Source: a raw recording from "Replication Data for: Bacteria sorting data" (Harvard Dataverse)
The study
The deposit holds videos and images of Group A Streptococcus inside a deterministic lateral displacement (DLD) device (device 1) and in batch. DLD is a microfluidic pillar array that sorts particles by effective size. The species is non-motile, so movement is passive; whether the bacteria were alive is not recorded.

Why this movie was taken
It is one of several short clips of passages along pillar rows; others show two outlets and an outlet reservoir. Flow runs left to right. The authors cropped it to about two pillar rows, apparently in the section with the first critical diameter (inferred). Large fixed circles are pillars, not cells; small moving objects, if seen, are inferred to be bacteria or clusters. Top: transmitted light (probably brightfield). Bottom: the same frames, lightly smoothed, with static background and pillar vibration subtracted; mid-grey is no change, dark and bright are optical contrast, and faint pillar outlines are artefacts. There is no fluorescent marker and no recorded stimulus. 40X according to the file name; strain, flow rate, pixel size and frame interval are unknown. All 54 frames are shown, enlarged 2x, from a JPEG-compressed source.

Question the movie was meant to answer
What path do bacteria or clusters take relative to the pillar rows as flow carries them through the array?

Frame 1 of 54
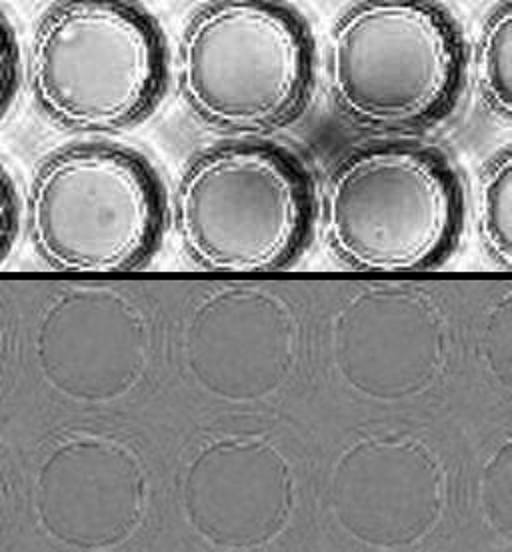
Group A Streptococcus is a non-motile coccus, known from other work to be roughly a micrometre or less across. Its cells divide in successive parallel planes and often stay joined, so a population can contain single cells, pairs, chains and tangled clusters. Here the flow between the pillars must do all the transport, carrying bacteria left to right. In DLD arrays generally, each row is slightly offset from the last, and a particle's effective radius decides which streamline its centre can follow. Below the critical diameter it keeps to its streamline and periodically slips between pillars in a zigzag; above it, each pillar pushes it sideways and it stays in its lane, the bumped mode. A chain complicates this, because it can tumble or align in shear and present either its width or its length to a pillar, so growth form and cell separation may influence sorting as much as cell size does.

The clip will test which path a passing bacterium or cluster takes along these two pillar rows. For now the lane and gaps hold no identifiable bacterium: the subtracted view shows only residual pillar outlines, and the dark patch in the lane of the raw view disappears there, so it is static background rather than a travelling cluster.

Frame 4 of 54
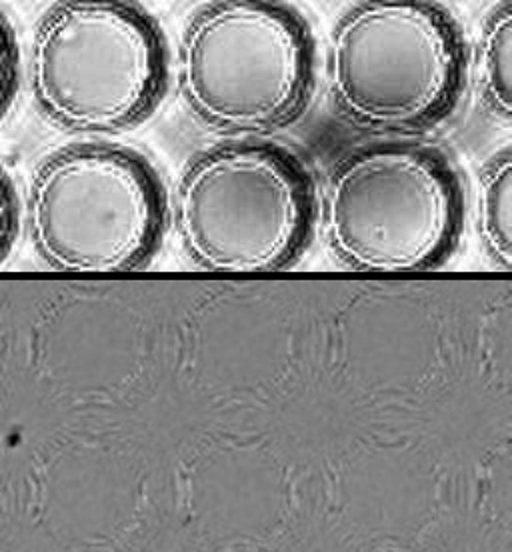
A probable bacterium or small cluster has now entered the lane, carried downstream by the flow since the cells have no motility of their own. It first appears at the upstream edge and has advanced only a little in each of the following frames, keeping nearly level beside the lower pillar row. It sits well below the lane's midline, in the wider space between successive pillars, where the stream probably slows as it expands; closeness to the lower pillars would slow it further.

The latest view shows a dense body with a fainter lobe at its upper downstream side. That could be a pair, a short chain or a loose clump of cocci, but separate cells are not resolved, and a non-bacterial particle is not excluded. It is already nearly halfway across the mouth of the gap between two lower-row pillars. Turning down into that gap would suggest zigzag motion, while passing over the next pillar would fit bumping; neither has happened yet.

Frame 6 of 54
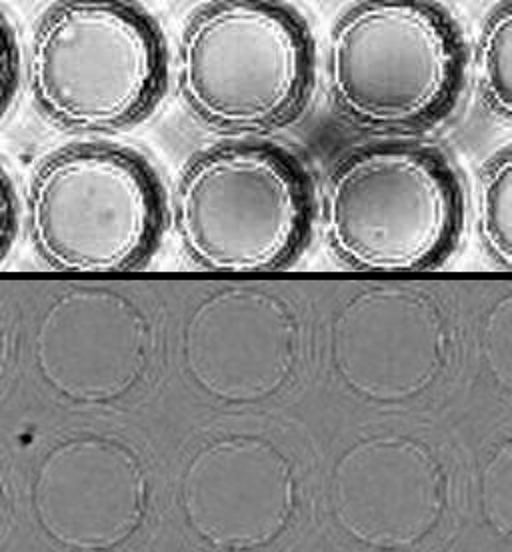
The flow has carried the probable bacterium or cluster past the middle of the gap mouth between the first two lower-row pillars without turning it into that gap. It advances by similar small steps in each frame and stays level, so at this point its streamline still runs along the lane. That leans slightly toward passing over the next pillar, but the choice is not settled: a zigzagging particle could still be drawn down over the rest of the opening, and one level passage would not by itself prove bumping.

The fainter lobe stays on the upper downstream side of the dense body, moving with it and with no clear rotation. The two parts are therefore probably joined, as in a pair, a short chain or a small clump with one part out of focus, although an optical fringe could look similar. Shear is probably weak in this wider space, so little tumbling would be expected until the particle squeezes past the next pillar.

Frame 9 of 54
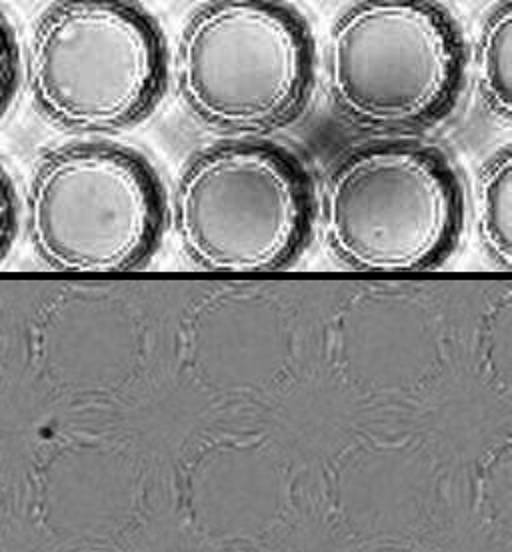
The flow has carried the probable bacterium or cluster past the gap mouth without drawing it down, and it is now climbing over the upstream shoulder of the next lower-row pillar. Its path, nearly level before, bends upward more with each frame while its forward steps lengthen slightly. Both changes fit fluid converging and speeding up as it enters the narrow passage between the facing pillars.

This passage keeps the particle in its lane, strengthening the lean away from a zigzag at this gap. It does not yet establish bumping, because a small particle following the curved streamline would also rise here. Displacement by the pillar would require its centre to be pushed off that streamline, and no contact is resolved.

The faint lobe keeps its upper downstream position but looks weaker in the latest frame. That could reflect a slight tilt or change in depth of a joined cell or clump; tumbling is not evident.

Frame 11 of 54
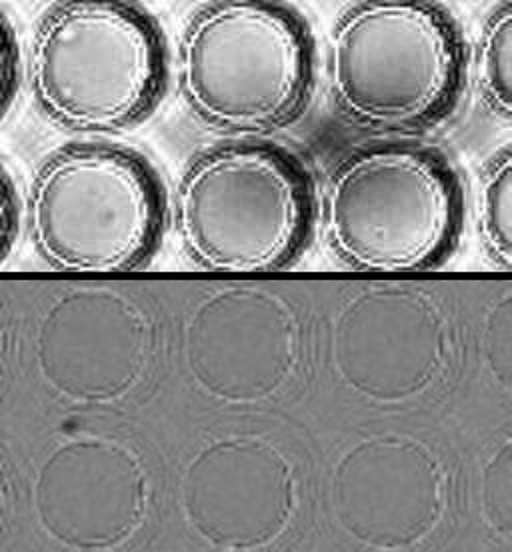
The converging flow is now drawing the probable bacterium or cluster into the narrow passage between the first pair of facing pillars, and it is accelerating. Its forward step over the latest frame is about half as long again as the one before, and it rises more steeply, so it now travels just below the middle of the passage. Fluid must speed up where the channel narrows, so a passive particle would do the same.

The dense body has become fainter and stretched along the flow, and the separate upper lobe is no longer distinct. A joined pair or short chain may be turning its long axis into the stream, as elongated particles tend to do in converging flow, but motion blur or a change in focus could give the same look. If it is aligning, it would present its width rather than its length to the pillar, reducing its effective size. Whether the pillar has displaced it remains open, since streamlines also rise here.

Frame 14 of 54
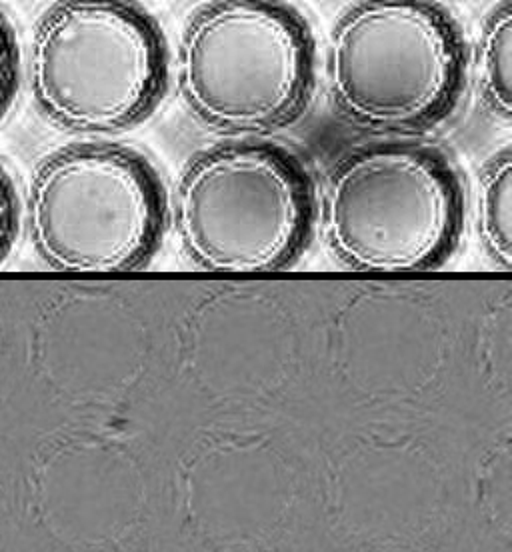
The flow has carried the probable bacterium or cluster through the first narrow passage and out onto its downstream side. Its earlier climb flattens as it rounds the crest of the lower pillar, and it is now level or dipping very slightly. The longest of its three forward steps is the middle one, as it crosses the crest, and the latest is shorter again. It has therefore passed its peak speed, as a passive particle would where the channel is narrowest and the stream fastest.

The particle crosses just below the middle of the passage with visible space on either side. No contact with the lower pillar is resolved, so simple streamline-following explains the path, although fringes blur the true pillar edge. The next test is whether it sinks toward the gap beyond this pillar.

A faint lobe shows again on the upper downstream side, much where it was before the passage. If it is the same joined part, this weakens my earlier suggestion that a pair or chain was aligning with the stream; pillar fringes could also mimic it.

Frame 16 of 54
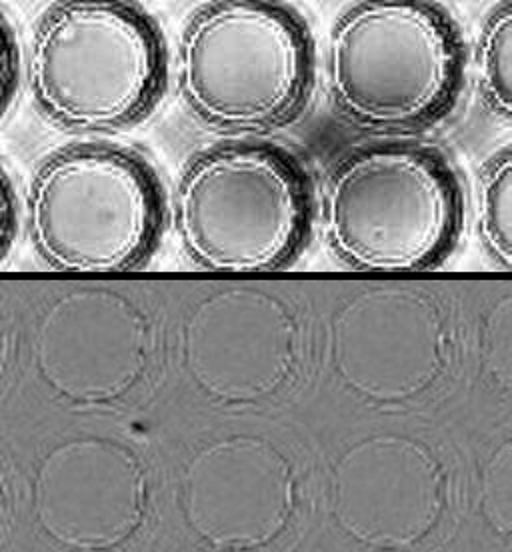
The diverging flow is now slowing the probable bacterium or cluster as it leaves the narrow passage and enters the next wider space. Its latest forward step is clearly shorter than the one before, and it sinks slightly over the downstream shoulder of the lower pillar. Both changes mirror its rise and acceleration on the way in, as expected for a passive particle where streamlines spread and the same flow fills a wider channel. The descent is still shallow, so it does not yet signal a turn into the next lower-row gap.

The particle now appears as one compact, slightly elongated body tilted down along its path, without the separate upper lobe. The lobe in the previous note was therefore probably pillar fringes, so it no longer counts against alignment with the stream. A pair or short chain lying along the flow remains possible, but the tilt is close to the resolution limit and could be optical.

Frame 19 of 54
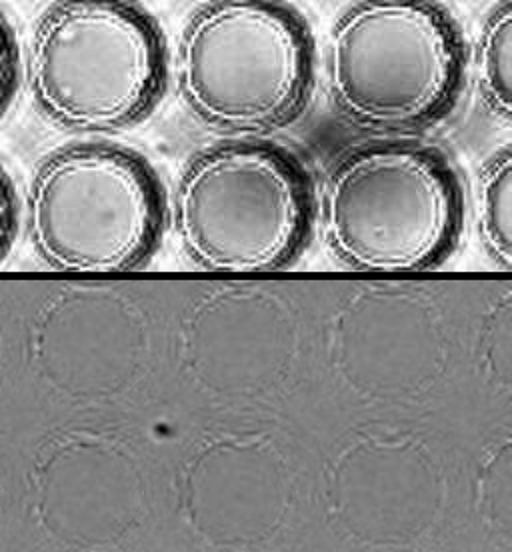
The expanding flow has carried the probable bacterium or cluster to the mouth of the next lower-row gap, and it is not turning in. Its shallow sink off the pillar's shoulder has faded to a nearly level path, while its forward steps stay short and roughly equal, as expected if a passive particle meets the same slow, widened flow once per pillar. It does not return to its earlier height, however: it lies about 8% of a pillar spacing below the midline, against about 13% in the previous opening. One pillar has thus been followed by a shift away from the lower row, the opposite of a zigzag slip. A push by the pillar, a turn of an elongated particle or a locally slanted stream could each explain it. The particle is only about halfway across the opening.

A fainter extension on the downstream side of the dense body shows again here, away from the narrow passage, so attributing the lobe to pillar fringes alone now looks less secure. A joined cell or small clump is plausible. The extension's angle shifts slightly between frames, which could be a small rocking motion or focus and noise, and no full tumble is seen.

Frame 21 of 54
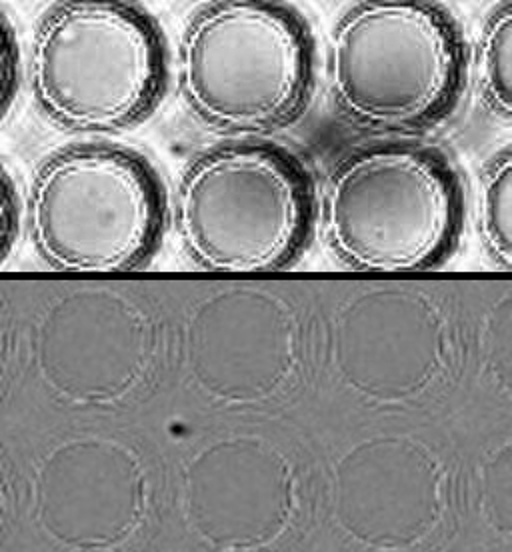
The slow, widened flow has carried the probable bacterium or cluster past the middle of the second lower-row gap without drawing it down. Over these two frames it makes short, nearly equal forward steps and stays level, and it now nears the upstream shoulder of the next pillar. A turn into this gap is therefore becoming unlikely, as the particle has held its lane across most of two successive openings. That fits bumping, but a small particle in zigzag mode can also pass several gaps before slipping through one, so two level passages do not settle the mode. No pillar contact is visible here.

The fainter downstream extension persists, now lying nearly along the flow after tilting slightly downward two frames ago. A joined pair or short clump could be rocking slightly in weak shear, though the change is close to the noise. Its persistence here makes a real second part somewhat more plausible, but cells remain unresolved.

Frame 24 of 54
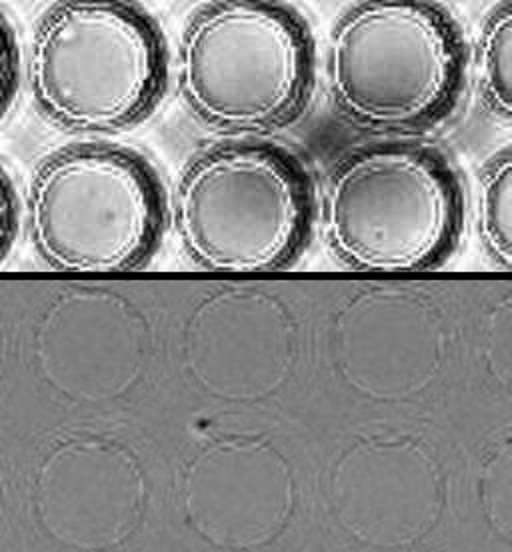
The converging flow is lifting the probable bacterium or cluster over the upstream shoulder of the next lower-row pillar, so it has now crossed the second gap without slipping through. Its path is level at first, then rises gently in the last two steps as its forward advance lengthens slightly. The climb at the previous pillar began the same way, as expected for a passive particle meeting the same slow opening and narrowing passage once per pillar. Staying in the lane past two gaps fits bumping, but a zigzagging particle could do this between slips, and no contact shows the pillar pushing it off its streamline.

The dense body now looks smaller, with its faint extension tilted up along the rising path. A joined pair or short chain may be turning with the local flow, but a similar fading occurred at the last pillar's shoulder, so fringes or focus near the pillar remain equally plausible.

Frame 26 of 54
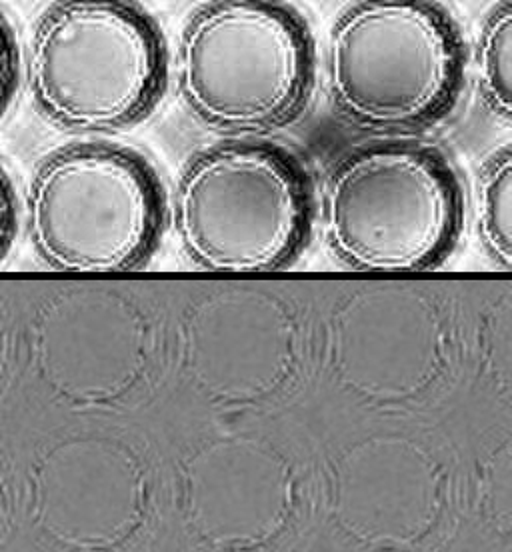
The converging flow is carrying the probable bacterium or cluster into the second narrow passage, and it is speeding up as it goes. Its forward step over the latest frame is almost half as long again as the one before. It keeps rising and is now just short of the lower pillar's crest, at about the middle of the passage. This repeats the climb and acceleration at the first passage, as expected for a passive particle squeezed through each constriction with the stream. There is still space between it and the lower pillar, and no abrupt sideways kick, so nothing shows that contact is displacing it. Its lane is kept, but the mode stays open.

The dense body has again faded and spread. Because this recurs at the same stage of each passage, pillar fringes and faster motion probably explain it better than a chance rotation. A joined pair or chain could also realign each time, but its orientation cannot be read here.

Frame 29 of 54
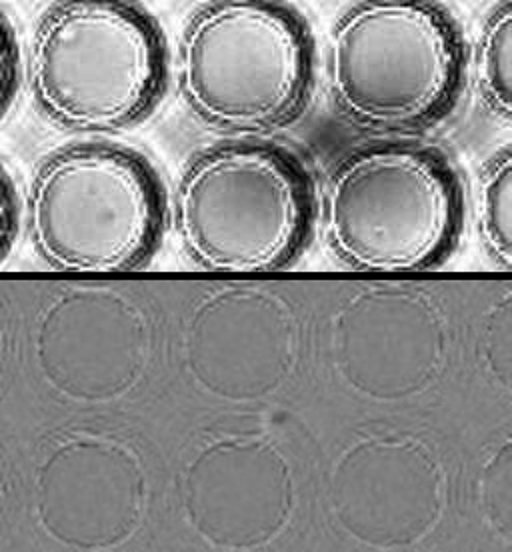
The flow has carried the probable bacterium or cluster over the second lower-row pillar's crest and out along its downstream shoulder, close to the middle of the passage. Its earlier climb has flattened into a nearly level path, and its forward steps are nearly equal. It has therefore stopped gaining speed, as a passive particle would in the fastest part of the constriction, and the slowing expected beyond has not begun.

No sink toward the next lower-row gap is visible, and the particle clears the lower pillar without resolved contact. A level path near mid-passage can be explained by streamline-following alone, so lane-keeping continues without showing that the pillar displaces it.

The dense body was spread out near the crest and is slightly better defined on the far side, though still faint and diffuse, with a bright patch just upstream. Fading at the same stage of both passages favours pillar fringes or focus over a lasting change in cell arrangement; the patch could be refraction by the particle or a second part.

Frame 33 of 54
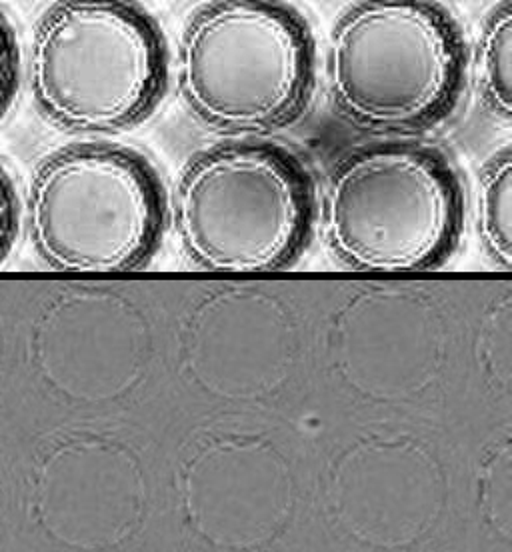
The widening flow has slowed the probable bacterium or cluster to about half its speed in the passage and lowered it slightly off the second pillar's shoulder, bringing it about halfway across the next lower-row opening. The small sink levels out, so no downward turn has begun. This third level approach continues the lane-keeping, but half the opening remains.

The particle is working away from the lower row. It lay about 13% of a pillar spacing below the lane's midline in the first opening and 8% in the second, and is now only about 4% below. If this continued, a flow tilted slightly toward the upper row could eventually carry it through an upper gap; small pushes from the lower pillars, or an elongated cluster turning as it passes them, could give the same trend. Three openings are too few to tell these apart.

The compact dark body now has a bright rim, mainly upstream, and no distinct downstream extension. It lies in a shaded part of the field that dims its contrast, so a faint joined cell could be hidden here.

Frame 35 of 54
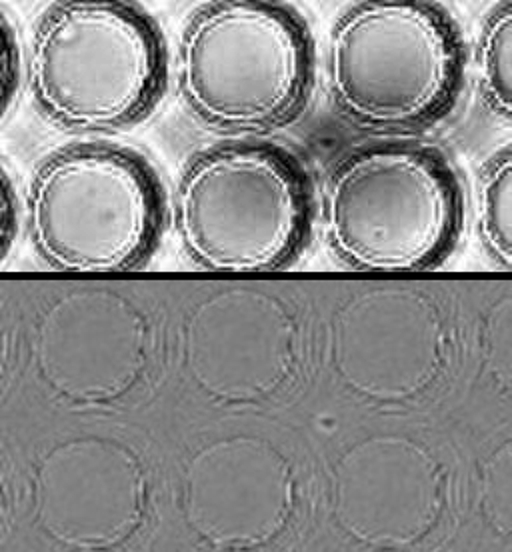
The slow, widened stream has carried the probable bacterium or cluster past the middle of the third lower-row opening without drawing it into that gap, and it is now close to the next pillar's upstream shoulder. Its two forward steps are short and nearly equal, and its height in the lane hardly changes, so the acceleration into the next constriction has not begun.

It travels only slightly below the lane's midline, where opposing pillars would bend the streamlines least. From there, keeping to the lane needs no push from the lower row. This path adds little evidence for bumping, while the possible drift toward the upper row stays open because no further rise shows here.

The particle remains a compact body with a surrounding bright rim and no distinct extension, but the dim field here would hide a faint one. A single cell, a pair and a tight clump all remain possible, and no tumbling is visible.

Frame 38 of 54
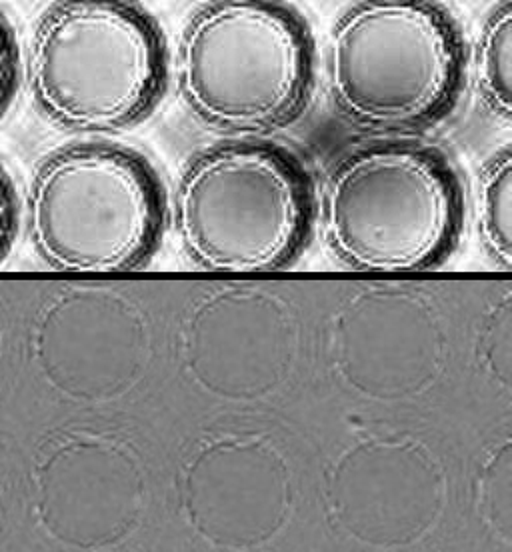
The converging flow is drawing the probable bacterium or cluster over the upstream shoulder of the third lower-row pillar, so it has now passed the third lower-row gap without slipping through. Its forward steps lengthen modestly overall, as expected where the passage narrows, but it rises only slightly, far less than on its steep approach to the first passage. That difference fits its new position close to the lane's midline, where streamlines bend least between facing pillars. It remains clear of the lower pillar, so the stream alone can carry it, and this third crossing supports lane-keeping without showing bumping.

In the latest frame the compact body with its bright rim becomes elongated, its downstream end tilted slightly down although the path is nearly level. A pair or short chain could be rotating as the flow narrows. However, the particle also changed appearance when approaching the earlier passages, so pillar fringes or focus remain just as likely.

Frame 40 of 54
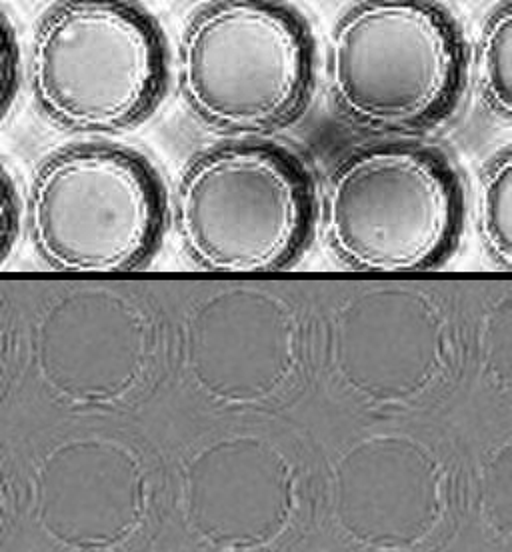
The converging flow is speeding the probable bacterium or cluster into the third narrow passage, where it now lies just short of the narrowest point. Its latest forward step is roughly a fifth longer than the one before, and it rises only slightly, to about the lane's midline. It crossed the first passage just below the middle but reached about this same height at the second, so its movement away from the lower row has not visibly continued from the second passage to the third. A steady drift toward the upper row therefore gains no support here. No contact is resolved, and fringes beneath the upper pillar now overlap the particle, making its height uncertain.

The downward tilt seen two frames ago is lost, first to a slightly upward slant and then to a thin streak along the flow. A pair or short chain could be swinging into alignment, but the body also faded and spread at earlier constrictions, so fringes and faster motion remain the safer explanation.

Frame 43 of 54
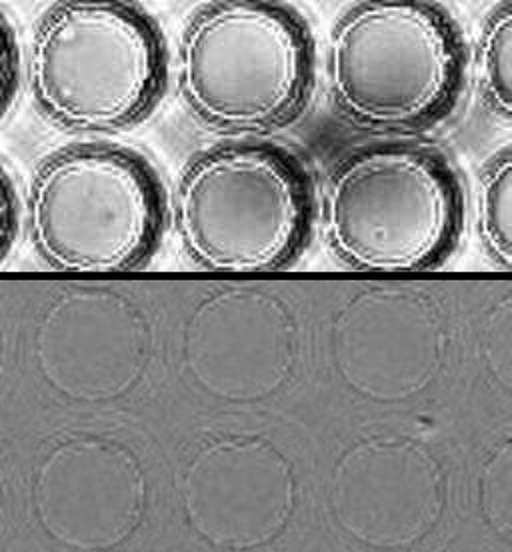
The fast stream has carried the probable bacterium or cluster through the third narrow passage and out beside the lower pillar's downstream shoulder. Its forward steps are roughly equal, so it has stopped accelerating, and the slowing expected where the channel widens has not clearly begun. It ends slightly lower, just below the lane's midline. This small sink fits streamlines starting to spread and is too slight to count as a turn into the next gap. The particle is nevertheless a little lower than at the same point beyond the second pillar, so the case for a steady drift toward the upper row weakens. No pillar contact is resolved.

The body is faint and streaked within the passage, then compact and darker again, with its downstream end tilted down and a bright patch below. A similar tilt followed the first passage, so a pair or short chain may be following the local flow direction, although fringes and focus could also produce it.

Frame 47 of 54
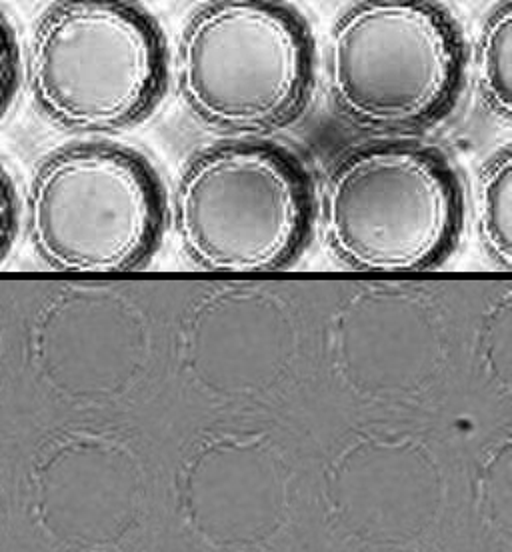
The expanding flow has slowed the probable bacterium or cluster and carried it about halfway across the fourth lower-row opening, still without turning it into the gap. Its forward steps shorten by roughly a third as it leaves the shoulder of the third pillar, then stay nearly equal. The slowing expected in my last note has therefore arrived. A small sink accompanies it and then almost levels out, as when streamlines finish spreading.

The particle now lies about 6% of a pillar spacing below the lane's midline, against about 4% in the previous opening. Its movement away from the lower row has stopped and slightly reversed. A steady push or a uniformly tilted stream would not reverse like this, so small changes in the particle's orientation or differences between pillars become more plausible causes of its sideways wandering. Following the stream still explains the path, with no need for contact with the lower pillars.

The body becomes denser, partly because it leaves the shaded part of the field, while the bright patch below it fades, so that patch was probably optical rather than a joined cell. A slight downward elongation remains, compatible with a pair or small clump, and there is no tumbling.

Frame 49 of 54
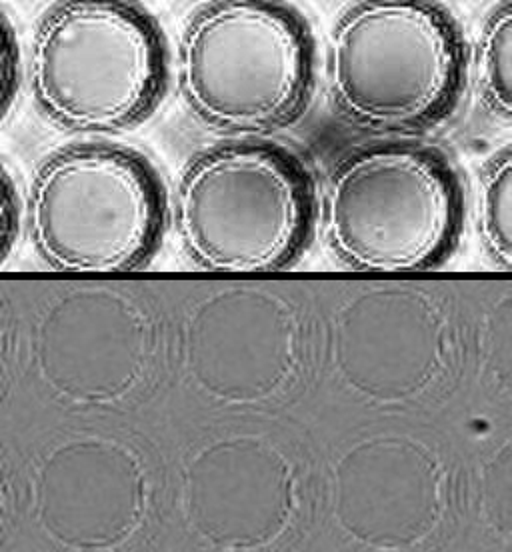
The slow, widened stream has carried the probable bacterium or cluster just past the middle of the fourth lower-row opening, still without drawing it into that gap. Its two forward steps are short and nearly equal, and its path stays level a little below the lane's midline. The small sink off the third pillar has therefore ended without becoming a downward turn, and the acceleration expected at the next constriction has not begun.

Its height is slightly closer to the lower row than in the previous opening, while remaining above its heights in the first two. Sideways position is therefore wandering by a few percent of a pillar spacing, neither drifting steadily nor repeating exactly. Such a path could belong to a bumped particle, but also to a small particle following its streamline between slips, particularly if this array's zigzag period spans more than the few pillars in view.

The particle stays dense, compact and slightly elongated nearly along the flow, with no tumbling. A pair or short clump remains plausible, though its cells are unresolved.

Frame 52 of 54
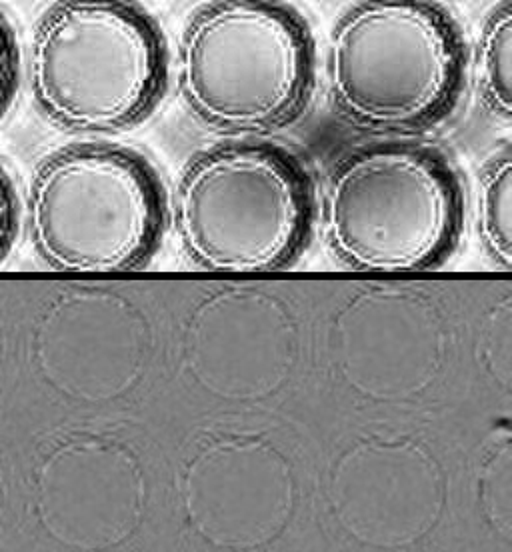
The stream has now carried the probable bacterium or cluster across the fourth lower-row opening and onto the upstream shoulder of the next lower pillar, so it has again passed a gap without slipping through. Its path is level at first and rises very slightly in the last step. Its forward steps are short and lengthen only marginally, as expected where the flow just begins to converge. The shallow rise resembles its approach to the third pillar, which again fits a particle just below the lane's midline being carried by gently curved streamlines. No pillar contact is resolved, so four crossings show lane-keeping but cannot separate bumping from a zigzag with a longer period.

In the latest frame the body is drawn out, its downstream end slightly lowered and a bright patch beneath. A similar tilt appeared at the previous upstream shoulder, so pillar fringes are a likely cause. A pair or short chain turning at the same stage remains possible, but the edge of the view now cuts the body off.

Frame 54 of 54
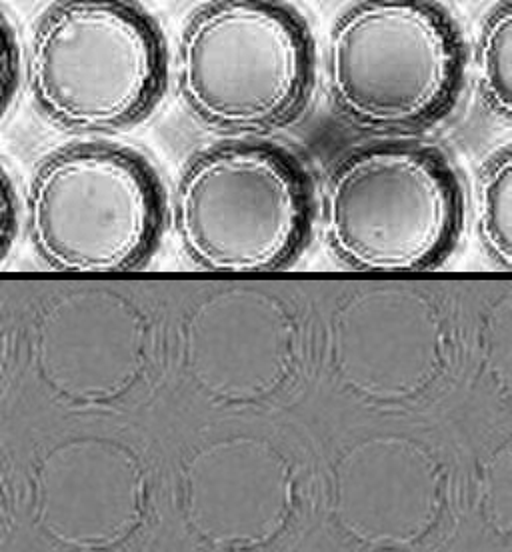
The stream has carried the probable bacterium or cluster out of view along the same lane. Only its trailing part remains at the downstream edge in the next-to-last frame, rising slightly beside the next pillar's shoulder, and the lane is empty in the last. Nothing was left behind or seen to follow, so its exit gives no sign of sticking or break-up, and the clip rests on one particle.

Its visible path crosses four lower-row openings without entering a gap, about twice as fast in each narrow passage as in the openings. It moved from near the lower pillars toward the midline over the first three openings, then came slightly back in the fourth. A bumped particle would be expected to settle at one repeated distance from the pillars that displace it, and this one did not clearly do so. Small changes in orientation could make an elongated particle wander, so bumping is not excluded, but no pillar contact was resolved. A longer zigzag remains possible, and whether this was a single coccus, pair, chain or clump is unsettled.

